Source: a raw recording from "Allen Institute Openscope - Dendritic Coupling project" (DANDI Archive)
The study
Awake, head-fixed mice, free to run on a wheel, watch Gabor-patch sequences and natural movies whose patterns are violated in later sessions. Two depths of visual cortex are imaged at once to ask whether coupling between apical dendrites and cell bodies depends on how well visual input matches predictions.

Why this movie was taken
It is one of many recordings, not chosen for what it shows, and may be uneventful. Female mouse 662470 (Rbp4-Cre;Camk2a-tTA;Ai93, 84 days), anteromedial visual area; two-photon GCaMP6f in layer 5 pyramidal neurons, brighter when calcium rises. Left: nominal depth 15 µm, aimed at apical dendrites. Right: 357 µm, aimed at cell bodies. Bright cells can ghost at the same spot in the other panel. Movies play forward only: 'worms' 0.8-9.8 and 10.8-19.8 s, 'flower' 20.8-29.8 and 30.8-39.8 s, 'worms' 40.8-49.8 s, with 1 s blanks between. Running, in 2.5 s means, is intermittent, 0-8 cm/s. The clip lasts 50.17 s: 160 frames, about 0.3 s each, every one averaging three raw frames (9.5 Hz), so fast events are blurred. Data were motion-corrected and denoised; contrast is fixed but separate per panel, and panels were shrunk. Scale not recorded; the view may be rotated or mirrored.

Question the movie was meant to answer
How does calcium activity in each plane behave over time during familiar movies, and are the two planes related?

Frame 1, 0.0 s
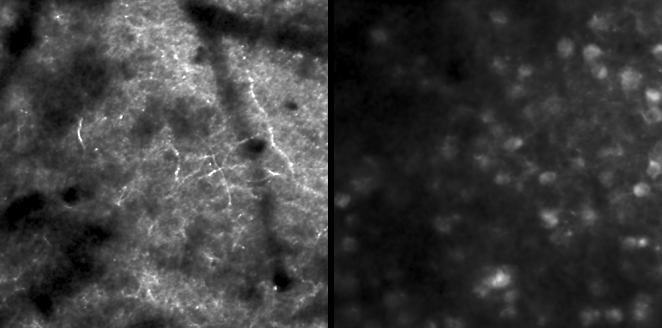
These are layer 5 pyramidal neurons of anteromedial visual cortex, sampled at two depths. Their cell bodies lie in the deep plane, and each sends an apical dendrite toward the pia, where it branches into a tuft. From other work, the soma integrates mainly basal, feedforward-driven input, while the tuft receives much of the long-range feedback. Backpropagating spikes can carry somatic activity up to the tuft, and dendritic calcium spikes can push the soma into bursts. Calcium entering in either case brightens GCaMP6f, which decays over hundreds of milliseconds, so the signal is a smoothed report of activity. The recording asks whether the two compartments rise together as familiar movies play.

The screen is still blank, so this is a pre-stimulus state. In the shallow plane, a few thin, beaded processes stand out from a dense mesh of fine neurites, interrupted by unlabelled blood vessels. In the deep plane, scattered somata differ in brightness, and several show a dimmer centre, as expected when GCaMP stays out of the nucleus. One frame cannot separate active cells from those with high expression or better focus. Nor can any tuft branch be matched to its soma, because the connecting trunks lie between the planes.

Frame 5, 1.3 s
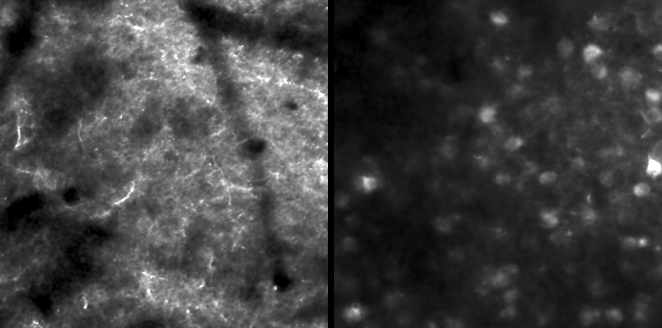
Activity is passing among different small subsets of neurons and tuft branches rather than rising everywhere at once. In the shallow plane, the long branch beside the vessel and several central ones lose most of their signal by 0.3 s, so much of their earlier brightness was a calcium transient that was already ending. Another set, including an oblique branch and several lower ones, lights up by 0.6 s. The lower ones then fade by 1.3 s as a branch near the left edge strengthens.

Deep somata brighten more gradually and at staggered times: two toward the top from 0.3 to 0.6 s, then one at the left and one at the right edge from 0.9 s, and others at 1.3 s. The right-edge soma keeps climbing, probably through repeated spiking.

The two upper somata are already rising by 0.3 s, wholly before the movie's 0.8 s onset, so their activity was ongoing. The 0.6 s frame runs past onset, so the tuft branches in it are less certain, though a visual response that early would have to be very fast. The later rises could be visually driven, but one onset cannot show that. Both planes are active, yet overlapping timing does not establish coupling within a cell.

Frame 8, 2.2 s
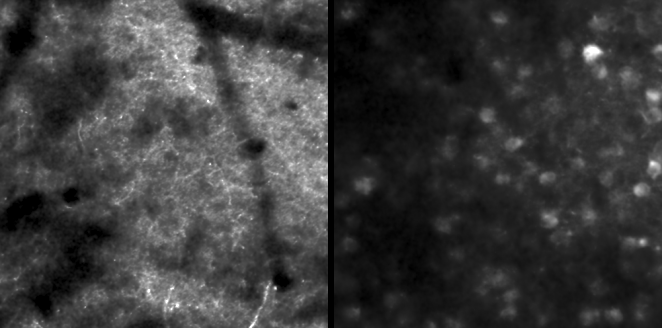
The neurons that were active at movie onset are now quieting while others take over, so activity remains sparse and staggered about 1.4 s into the movie. The right-edge soma falls steadily from its 1.3 s peak and its dimmer centre reappears, suggesting that its spiking has slowed and calcium is being cleared. The left-edge and lower-left somata also fade. The upper soma instead climbs until 1.9 s and stays bright, so it is probably still firing, although display clipping could hide a plateau or further rise.

In the tuft plane, the oblique branch loses most of its signal by 1.6 s, with the left-edge branch following by 1.9 s. A branch beside the lower vessel and a small cluster near it then light up; the cluster dims by 2.2 s while the branch persists. The thin branches' faster decline fits their high surface-to-volume ratio, which speeds calcium clearance, but shorter inputs would look similar. These different clearance rates alone could separate dendritic and somatic timing, so the mismatch is not evidence of uncoupling.

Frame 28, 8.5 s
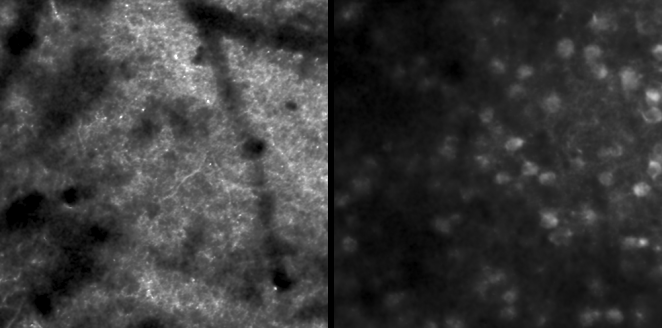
Layer 5 output stays sparse as the movie plays, with a few neurons active at a time. The upper soma fades after 2.2 s, while a central soma flares at 2.8-3.2 s and a lower one at 4.4-4.7 s. The right-edge soma is active again from 5.4 s, an upper-right soma from 5.4-5.7 s, and three others at 7.3-7.6 s. Most dim within about a second, as expected if brief spike bursts end and calcium is cleared; the upper-right soma stays bright until 6.6 s, so it probably keeps spiking. By 8.5 s both planes are quiet. Different movie content could drive this turnover, as could running or ongoing activity; the repeat at 10.8 s can test whether timing recurs.

In the shallow plane, the branch by the lower vessel is dim by 3.2 s. A long, beaded process along the vessel lights up at 5.4 s, peaks at 5.7 s and is dim by 6.3 s. It could be a tuft dendrite or a layer 5 axon. Its flare coincides with the rise of both the right-edge and the upper-right soma, so timing alone cannot assign it to either or show coupling.

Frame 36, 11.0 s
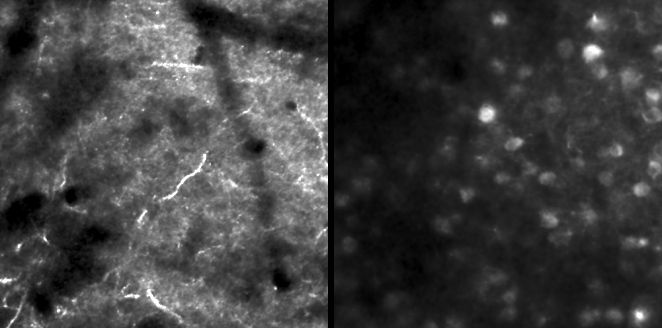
Layer 5 activity stays low through the movie's last second, then builds during the blank into a burst of many neurons and tuft branches that spans the next onset. A few somata, including the upper one, brighten by 10.1 s. The central tuft branch and several lower ones are already lighting up by 10.4 s, about 0.4 s before the movie returns. The burst was therefore not started by that onset. It may follow movie offset, or reflect running, arousal, or perhaps anticipation of the familiar sequence.

The central branch doubles its signal by 10.7 s and peaks at 11.0 s, when more branches join and three somata become intensely bright, while two that peaked at 10.7 s are already dimming. The movie's onset could have added to this later part.

The central branch brightens along its whole visible length, which suggests a branch-wide event, probably backpropagating spikes or a dendritic calcium spike rather than scattered synaptic inputs. Both planes become more active together, but shared input could do this without coupling within cells.

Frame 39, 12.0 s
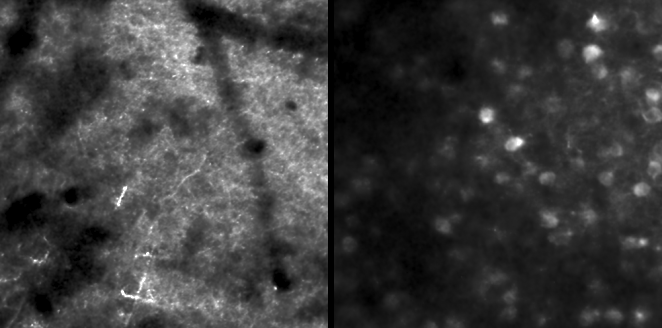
The widespread burst around movie onset is ending, and activity is returning to a few neurons and tuft branches. In the tuft plane, the central branch fades along its whole length and is faint by 11.7 s. The lower branch and several near the edges also dim, which suggests that the events driving them have stopped and calcium is being cleared. The brightest somata decline more slowly, and the topmost one peaks only around 11.4-11.7 s, so neurons leave the burst at different times.

A new set of short tuft segments, one left of centre and several below it, appears by 11.7 s and stays bright at 12.0 s. Their shared timing suggests sister branches of one tuft crossing the plane, though separate cells with common input would look similar. A central soma brightens at 12.0 s, but with no traced trunk, and with GCaMP rising more slowly in somata, this lag cannot show that the tuft drove it.

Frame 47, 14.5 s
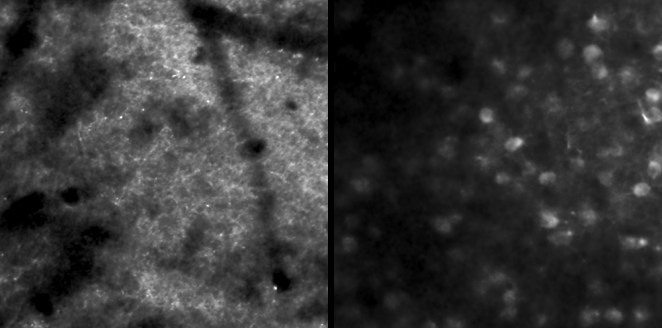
Activity is becoming sparser in the tuft plane while deep somata still fire in turn. The short tuft segments weaken after 12.3 s, as the central soma peaks, and have gone by 12.9 s; the soma takes until 14.5 s to dim. That order fits faster clearance in thin dendrites, so it does not show tuft activity driving this cell. Its neighbour brightens again at 13.6 s after partly fading, together with an upper soma, suggesting renewed spiking.

A thin process among the deep somata, probably an apical trunk, rises at 12.3 s and peaks at 12.6 s, in step with a tuft cluster beside the upper vessel. They may be trunk and tuft of one neuron, but one match could be chance.

A tapered process at the right edge flares at 13.9-14.2 s and is fading by 14.5 s, while the adjacent ring-like soma barely changes. It is probably the apical trunk of a deeper neuron; no comparable tuft branch lights up, though its tuft may lie outside the field.

Two neighbouring lower somata flare with it, 3.1-3.4 s into the movie. One is the cell that fired at 4.4-4.7 s, 3.6-3.9 s into the first showing, so the timing is close but not exact.

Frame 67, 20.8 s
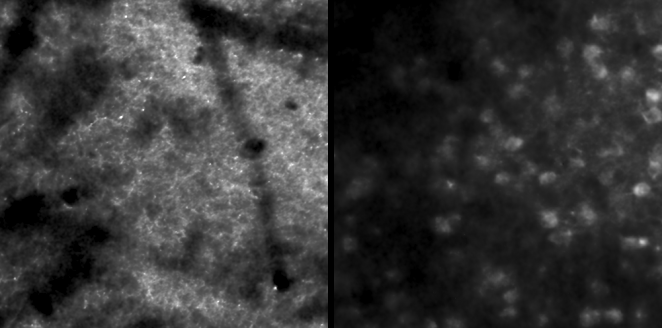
Layer 5 activity falls to a low level through the rest of "worms", broken by one brief event involving both planes. The central somata fade after 14.5 s. The diffuse signal also drops in both planes as the mouse stops running near 15 s, which fits lower background activity at rest, though slight axial movement of the brain could contribute.

From 15.8 s the tuft cluster beside the upper vessel lights up again with the thin process among the somata, and both stay high until 16.7 s, the same pair that rose together at 12.3-12.6 s. A second coincidence makes trunk and tuft of one neuron more likely. At 16.4-16.7 s further tuft segments flare as a deep soma near the right edge becomes intensely bright. Nearly all have dimmed by 17.7 s, which suggests a short burst of spikes or dendritic calcium spikes, then clearance. These segments do not overlie that soma, so they are not its ghosts, though a faint patch at its position is. Neither the process nor that soma fired at this point of the first showing.

By 18.6 s a lower-left soma, its lower-right counterpart and one short tuft segment brighten, then fade by 19.9 s; the first showing had no match. "Flower" is only just starting, so the lack of an onset burst means little yet.

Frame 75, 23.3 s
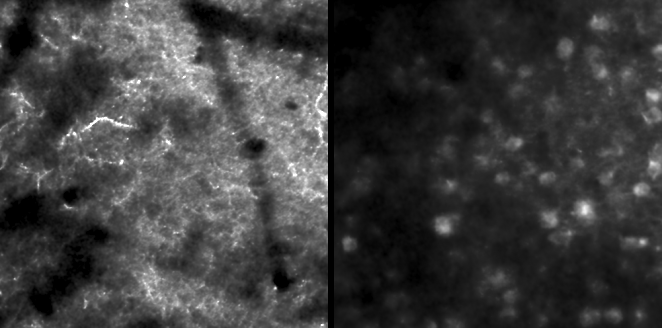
Tuft dendrites suddenly become active together after about two seconds in which only deep somata were visibly firing. "Flower" onset brings no widespread burst, so the surge near 10.8 s was not a general response to movie onset. Instead, an upper-right soma flares at 21.1 s, then a neighbouring upper soma and a lower one by 21.8 s. The lower one largely dims by 22.1 s, while the upper one stays bright through 22.4 s, probably through continued spiking. No obvious tuft event accompanies these, perhaps because their tufts lie outside the thin imaged plane or few backpropagating spikes reach them.

Between 23.0 and 23.3 s, a long branch at left, one at the right edge and many finer segments light up, as two lower somata brighten sharply. Such extended, near-simultaneous branch signals suggest backpropagating bursts or dendritic calcium spikes in several cells, probably sharing visual, feedback or running-related input. The repeat near 33.3 s can test whether this is movie-locked.

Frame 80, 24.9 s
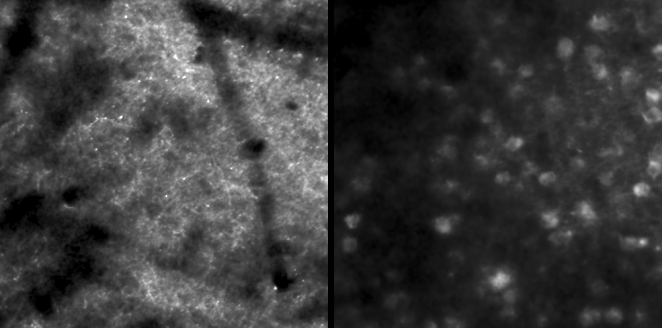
The tuft event recruits more branches, peaks at 23.7 s and then collapses within about 0.6 s, while the deep plane goes on to a new set of neurons. A curved branch and several lower segments join at 23.7 s, after the long left branch was already bright, so these branches did not all start together. A forked branch brightens through its branch point and all its visible arms, which favours a regenerative dendritic event or backpropagating spikes over isolated synaptic inputs. Nearly all are dim by 24.3 s, so that drive has probably stopped and calcium has been cleared.

The two lower somata also peak around 23.7 s, but decline more slowly. Two neighbours of one of them brighten at 24.0 s, with the tapered right-edge process rising more weakly. These are the same structures that fired at 13.9-14.2 s, and they do so at nearly the same point, 3.2 s into "flower" against 3.1-3.4 s into "worms". Their timing therefore recurs across different content. A left-edge soma appears at 24.6 s and a lower soma climbs to 24.9 s with no obvious tuft partner. The planes thus share a brief population event, but somatic activity also occurs without visible tuft signal; unsampled tufts could explain this without uncoupling.

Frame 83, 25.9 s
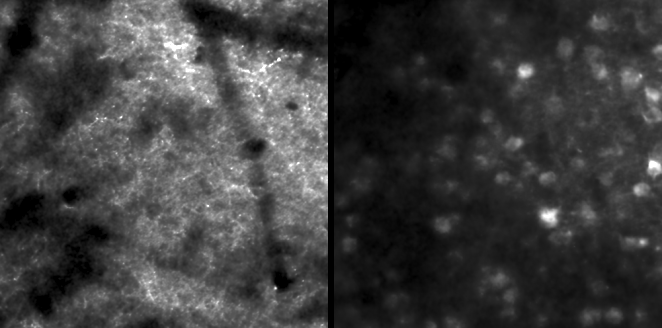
Layer 5 activity passes to new cells while the tufts stay quiet, until two tuft groups flare about 5.1 s into "flower". The lower and left-edge somata fade by 25.2 s, as calcium is cleared. At the same time, a soma between them and the right edge brightens steeply, and it stays bright through 25.9 s. One brief burst would probably have begun to decay by then, so repeated spiking is likely, though clipping could hide its true peak. The right-edge soma rises more gradually to 25.9 s, when an upper soma switches on within a single frame.

In the tuft plane, short segments beside the vessel and a beaded branch across it light up mainly at 25.9 s. The main segments do not overlie newly bright somata, so ghosting is unlikely. They coincide with the upper soma's rise but come well after the first soma's, so shared ancestry with the former is possible but unproven. The repeat near 35.9 s can test for movie-locking.

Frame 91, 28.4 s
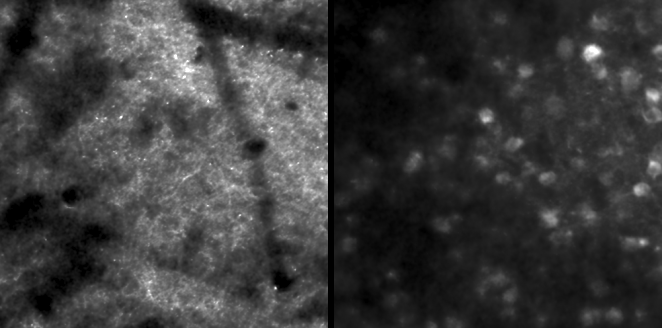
The two planes peak together once, then each is active without an obvious partner in the other. The upper soma peaks at 26.2 s, when the segments beside the vessel and the beaded branch also strengthen and a further branch joins at upper left. The tufts are dim by 26.8 s, while the soma fades over more than a second. The shared peak makes common drive or shared ancestry more plausible, but again proves neither.

From 26.8 s, branches beside the lower vessel light up. One is gone by 27.1 s, while its neighbour stays bright through 27.5 s, as a separate lower branch strengthens. No soma visibly brightens with them. These could be local dendritic events, or spikes from neurons whose somata lie outside the deep plane.

The reverse follows: two upper somata brighten at 28.1 s, one still rising at 28.4 s as a left soma joins, yet the tufts show only a faint central process. Incomplete sampling could explain both mismatches.

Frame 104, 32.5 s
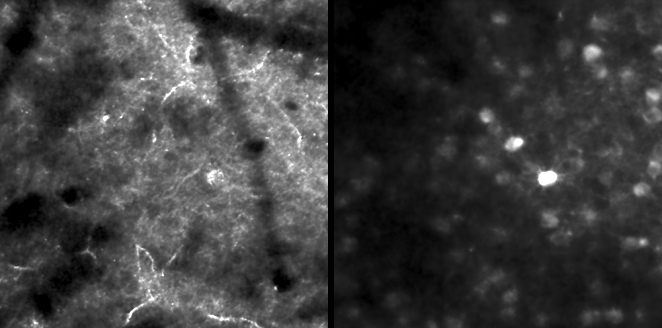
Layer 5 winds down as "flower" ends, then fires in two separate bursts around and early in its repeat. Through 30.3 s, activity passes between upper somata while the tufts show only brief local flares. One is the beaded process along the vessel at 29.7 s, as the upper-right soma brightens; the two also rose together at 5.4-5.7 s.

The first burst starts by 30.6 s, probably just before onset: several somata, including the upper one, are already strong. It peaks in the tufts at 30.9-31.2 s, when the central soma also becomes intensely bright. It recruits the central and lower branches that fired at 10.4-11.0 s, so part of the same ensemble has returned although the movie is different. By 31.9 s, most branches are dim while the upper and central somata remain bright, as expected from slower somatic clearance or continued spiking.

By 32.5 s, a different set of branches flares, including a lower fork, as the central soma's neighbour saturates and shows its basal dendrites, suggesting an intense spike burst. The round shallow patch at its position is almost certainly its ghost, whereas the branches are not.

The tufts were quiet at these times in the first showing, so content alone does not explain the bursts; running, arousal or feedback could. Shared timing again suggests common drive or coupling but cannot separate them.

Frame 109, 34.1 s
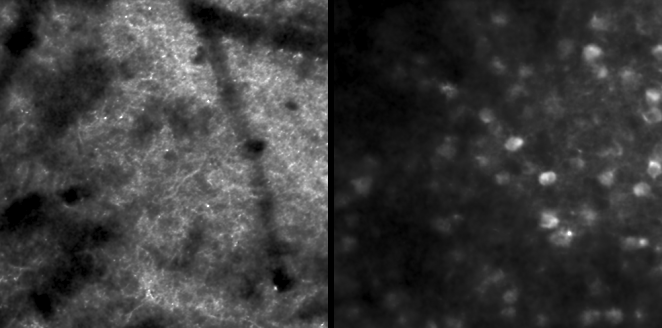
The burst is ending, and the tufts fall quiet at just the time they surged in the first "flower". Upper branches lose most of their signal by 32.8 s, while the lower fork stays bright then and fades mainly from 33.1 to 33.8 s. This suggests longer drive in the fork, or different parent cells. The saturated central soma declines through 34.1 s, its basal dendrites becoming indistinct sooner, as expected from faster clearance in thin processes. The round shallow patch fades with it, supporting its reading as a ghost.

No new tuft surge appears between 33.1 and 34.1 s, so the event at 23.0-23.7 s was not reliably movie-locked. The mouse was running at about 4 cm/s then and is still now, so running, arousal or feedback may have contributed.

Deep firing resumes without obvious tuft partners: a right-edge soma brightens at 33.8 s, then others at 34.1 s, including two lower neighbours. A bright spot beside one of these is probably a dendrite in cross-section. The two neighbours are the cells that fired at 24.0 s in the first "flower" and at 13.9-14.2 s in "worms", again about 3.3 s after onset. Their timing repeats, but since it does so in both movies it cannot reflect content unique to either.

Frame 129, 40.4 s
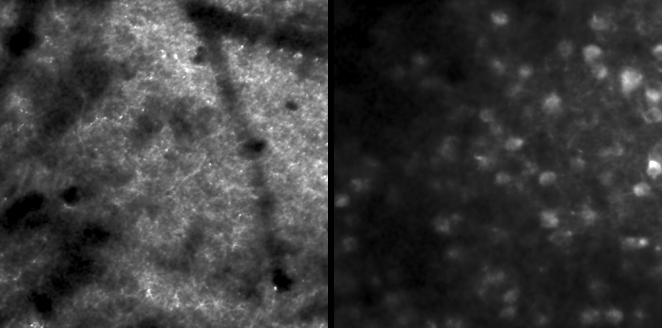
Layer 5 activity falls to a low level by 35.0 s, then returns as several small groups in which particular tuft branches and somata fire together again. The tufts show no surge at 36.3 s, when the first "flower" segments should still have been bright, so that event did not recur on time. An upper-right soma brightens instead, from 36.0 s, and the beaded process along the vessel and several lower segments follow at 36.9-37.2 s, as another upper soma becomes intensely bright.

At 37.5-37.9 s the long left branch flares with a lower-left soma. The same two rose together at 23.3-23.7 s, but the other lower soma of that event now stays silent. At 38.2-38.5 s the segments beside the vessel and the branch crossing it light up with the upper soma they accompanied at 25.9-26.2 s. The first meeting came 5.1-5.4 s into "flower" and this one 7.4-7.7 s in, so these partners keep together without keeping to the movie. That favours tuft and soma of one neuron, or a stable shared input, over chance. The somata bright here are not those of 28.1-28.4 s.

Most dim by 39.4 s. A further upper soma flares at the movie's end, and upper-right and right-edge somata brighten in the blank with only sparse tuft spots, probably reflecting a movie-offset response or ongoing activity.

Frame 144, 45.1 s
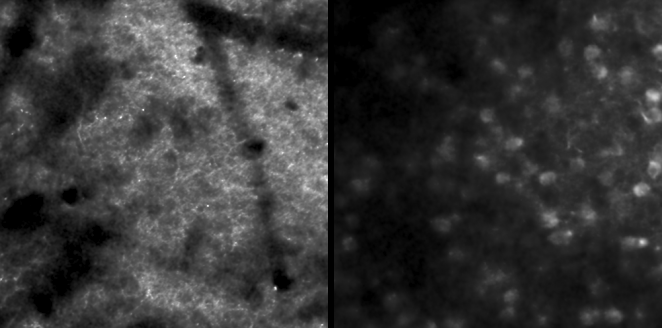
Layer 5 fires a brief burst around the third "worms" onset, then settles into staggered firing whose timing partly repeats the second showing. The right-edge and an upper soma are already rising at 40.4 s, in the blank. At 40.7-41.0 s many tuft segments, mostly lower ones, are bright as a central soma becomes intensely bright. The central branch of the 11.0 and 30.9 s bursts rejoins weakly at 41.3 s. By 42.0 s the tufts are dim and the right-edge and central somata are fading. Each of these three bursts began around or before onset, so ramping activity in the blank is at least as likely as an onset response.

At 42.9 s a long lower tuft branch flares as two upper somata peak. The branch is dim by 43.5 s while the somata decline more slowly, as expected from slower somatic clearance.

At 43.9-44.2 s the tapered right-edge process and a lower soma flare, with the tufts quiet. They are the same structures that flared at 13.9-14.2 s, again 3.1-3.4 s into "worms". The lower soma also fired 3.2-3.3 s into both showings of "flower", so its timing is tied to the movie's time course but not to one movie's content. Both have faded by 45.1 s.

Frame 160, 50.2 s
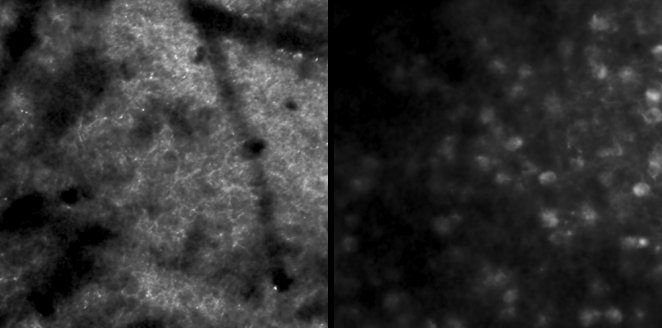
Layer 5 fires another short run of sparse events in both planes, then is quiet as "worms" ends. By 46.1 s a long beaded tuft branch lights up. From 46.4 to 47.3 s the tuft cluster beside the upper vessel and the thin process among the deep somata are bright together, as they were at 12.3-12.6 and 15.8-16.7 s. They have met in every event of either, so they are probably the tuft and apical trunk of one neuron.

At 47.0-47.3 s the curved left branch and the central fork flare as a lower soma rises. The same branches and soma were bright together at 0.0 s, yet this soma fired at 21.8 and 24.9 s with these branches dark. If they belong together, only some somatic bursts reach the tuft, as reported for layer 5 neurons of primary visual cortex, where about 40% of somatic events fade before it [PMC6974354]. A lower-left soma is weakly bright at 48.3-48.6 s and an upper one at 49.2 s, when the tufts have dimmed.

The thin process was also active 5.0-5.9 s into the second "worms", against 5.6-6.5 s here, and the lower-left soma again fires 7.5-7.8 s in. Movie-locked firing in a few cells is plausible. The intense right-edge soma of 16.7 s does not recur.

No new activity is evident at 50.2 s, 0.4 s after offset, weakening my offset-response suggestion.

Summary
Layer 5 pyramidal neurons receive mainly feedforward-driven input near the soma and much of their long-range feedback on the apical tuft. Spikes travelling up and dendritic calcium spikes travelling down can link the two. Here, activity was sparse and staggered, with small sets of somata and tuft branches taking turns, broken by brief population events. The larger tuft surges came at 0.9-1.3 s, 10.4-11.0 s, 23.3-23.7 s, 25.9-26.2 s, 30.9 and 32.5 s, with smaller ones near 40.7 and 47.3 s. Somata brightened each time. Different branches took part in most, but the same central branch fired at 11.0 and 30.9 s and weakly at 41.3 s. In three of the four blanks, activity rose before or at the edge of the next onset. Tuft signals halved in about 0.27 s and unsaturated somata in about 0.42 s (medians), as expected from faster calcium clearance in thin processes. Somata also fired without visible tuft partners (21.1-22.4 s), and tufts occasionally flared without visible somata (26.8-27.5 s). By 50.2 s both planes had returned to a low level.

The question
The movie answers partly. It shows clearly that calcium activity in both planes is sparse, transient and changing in membership. The planes are related at the population level: tufts and somata brighten together at 11.0, 23.3 and 32.5 s. They are also related in particular partners that fire together more than once at well-separated sites, which rules out ghosting: a tuft cluster and a deep thin process (12.6, 16.4, 47.3 s), vessel-side segments and an upper soma (26.2, 38.5 s), the long left branch and a lower-left soma (23.7, 37.9 s), and a curved branch with a fork and a lower soma (0.0, 47.3 s). This supports coupling within cells but does not prove it, because no trunk was traced and a stable shared input could do the same. Movie-locking is limited. The second and third "worms" resemble each other modestly in both planes, the first hardly does, and the 23.3 s tuft surge did not recur in the repeat. Responses to prediction violations were not tested.

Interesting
Extended branches brighten as units: the central branch at 11.0 s, and the lower fork with its arms at 32.5 s. This suggests backpropagating bursts or dendritic calcium spikes rather than scattered synaptic input. The lower soma that flares with the curved branch and fork at 0.0 and 47.3 s fires without them at 21.8 and 24.9 s. In primary visual cortex nearly all tuft events appear in the soma, while about 40% of somatic events fade before the tuft [PMC6974354]. The asymmetry here would fit, with moderate confidence. Faster imaging of one traced neuron, with local calcium-channel or NMDA-receptor block, would test it.

One lower soma fires 3.1-3.4 s after onset in four of five showings, at 14.2 and 44.2 s in "worms" and at 24.0 and 34.1 s in "flower". Timing that is shared by different movies points to a feature common to both, or to time since onset, rather than content of one. Confidence is moderate that the timing is real and low for its cause. Many repeats, other movies, and regression against running and pupil size would test it.

Several right-side somata look similarly bright at 0.0, 11.0, 23.3, 32.5 and 50.2 s. High GCaMP expression is likelier than tonic firing, but my confidence is only moderate. Comparing baseline with ΔF/F0, imaging at a calcium-insensitive wavelength and checking for nuclear filling in histology could separate expression, firing and poor cell health.

